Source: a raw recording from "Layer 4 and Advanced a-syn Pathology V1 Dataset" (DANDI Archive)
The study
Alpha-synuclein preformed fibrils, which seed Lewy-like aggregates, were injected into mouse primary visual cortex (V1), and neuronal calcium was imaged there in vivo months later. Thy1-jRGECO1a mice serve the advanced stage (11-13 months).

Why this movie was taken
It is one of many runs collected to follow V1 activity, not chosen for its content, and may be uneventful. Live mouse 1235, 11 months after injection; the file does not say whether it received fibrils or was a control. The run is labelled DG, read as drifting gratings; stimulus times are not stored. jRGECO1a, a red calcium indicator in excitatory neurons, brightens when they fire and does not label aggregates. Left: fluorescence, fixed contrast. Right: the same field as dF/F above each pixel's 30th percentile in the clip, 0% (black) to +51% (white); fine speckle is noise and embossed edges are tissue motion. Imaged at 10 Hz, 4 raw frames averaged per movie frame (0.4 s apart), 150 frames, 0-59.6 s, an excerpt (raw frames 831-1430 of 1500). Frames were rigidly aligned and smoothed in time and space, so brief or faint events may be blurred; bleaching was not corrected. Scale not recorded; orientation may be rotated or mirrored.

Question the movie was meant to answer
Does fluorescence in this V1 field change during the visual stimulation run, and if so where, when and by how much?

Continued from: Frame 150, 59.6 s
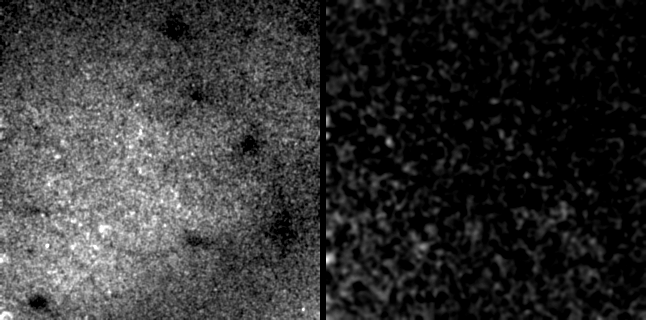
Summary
Excitatory neurons in this V1 field report calcium entry through jRGECO1a. Densely mixed dendrites and axons give a diffuse signal; single processes and small ring-like outlines, probably cell bodies, give compact ones. Vessels lack indicator and serve as depth landmarks.

The field began near rest. The neuropil then brightened and faded repeatedly, with most peaks 3-5 s apart: about 4-7% dF/F at 2.0, 6.0 and 10.4 s, 10% at 14.0-14.4 s, 20% at 17.2-17.6 s (the largest), 16% at 21.2 s, 8% at 26.0-26.4 s, 13-14% at 29.6 and 34.4 s, 11-12% at 36.8-38.0 and 42.4 s, 8% at 46.0 s, 13% at 48.0 s, only 4% at 50.4 and 52.4 s, and 11% at 54.8 s. The quietest states fell near 7.2 and 32.4 s. Compact structures flared to the display limit, often out of step with the neuropil, as at 34.4, 42.8-43.6 and 52.0-52.8 s.

The tissue's fine structure changed along with the diffuse signal far more than chance would give, so focal shifts probably contribute. But rises came in contrasting structural states (for example 17.2 and 42.4 s), and the capillary beside the lower vessel did not track them. Shared synaptic input remains possible.

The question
The movie answers this partly. Fluorescence does change. The neuropil rises by about 8-20% dF/F over much of the field in the larger episodes, more at the upper right at 16.8-17.6 s, the lower right at 34.4 s and the lower field at 42.4 s. Compact sites reach about 40-51% or more.

The swings have a rhythm of about 4.1 s, stronger than matched random fluctuations would give. Four other grating-labelled runs, one of them weakly, also peak near 4.0 s, while the one spontaneous run compared, from another mouse, does not. A stimulus-cycle response is therefore plausible. It is not shown: stimulus times are missing, the runs' phases did not align convincingly, and the rhythm cannot be separated from the structural changes. Bright and dim tissue rise by similar percentages, which argues against stray stimulus light. The baseline comes from the clip itself, and the largest values are clipped. Nothing here distinguishes fibril from control tissue.

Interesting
1. The ring-like lower-left structure flared three times, at 34.4-35.2, 42.8-43.6 and about 51-53 s, roughly 9 s apart; a site beside the large right-hand vessel flared with it the first two times. It may be a small cell firing repeatedly, but the tissue's structure also drifted over about 10 s, so one depth may be revisited; low to moderate confidence in firing. Volumetric imaging with a calcium-insensitive second label would test this.

2. A lower-edge group brightened near 20.8, 36.8 and 47.6 s, with one site shared by the first two and another by the first and last. Its members faded at different times after 48 s, which favours separate calcium transients, but depth remains a rival; low confidence in co-activation. Stimulus-aligned traces, with axial motion estimated from a z-stack, would separate them.

3. The roughly 4 s rhythm could be a visual response: in other mice, V1 neuropil responds strongly and reliably to moving gratings, and its stimulus-independent fluctuations are also coherent across the cortex [PMC5519560]. Arousal or movement locked to the stimulus is the main rival, because axial shifts of a few microns alter fluorescence in awake V1 [PMC7318612]. Moderate confidence in the rhythm, low in its cause. Recording stimulus times, pupil, locomotion and a vascular dye, including runs in darkness, would test which signal leads.

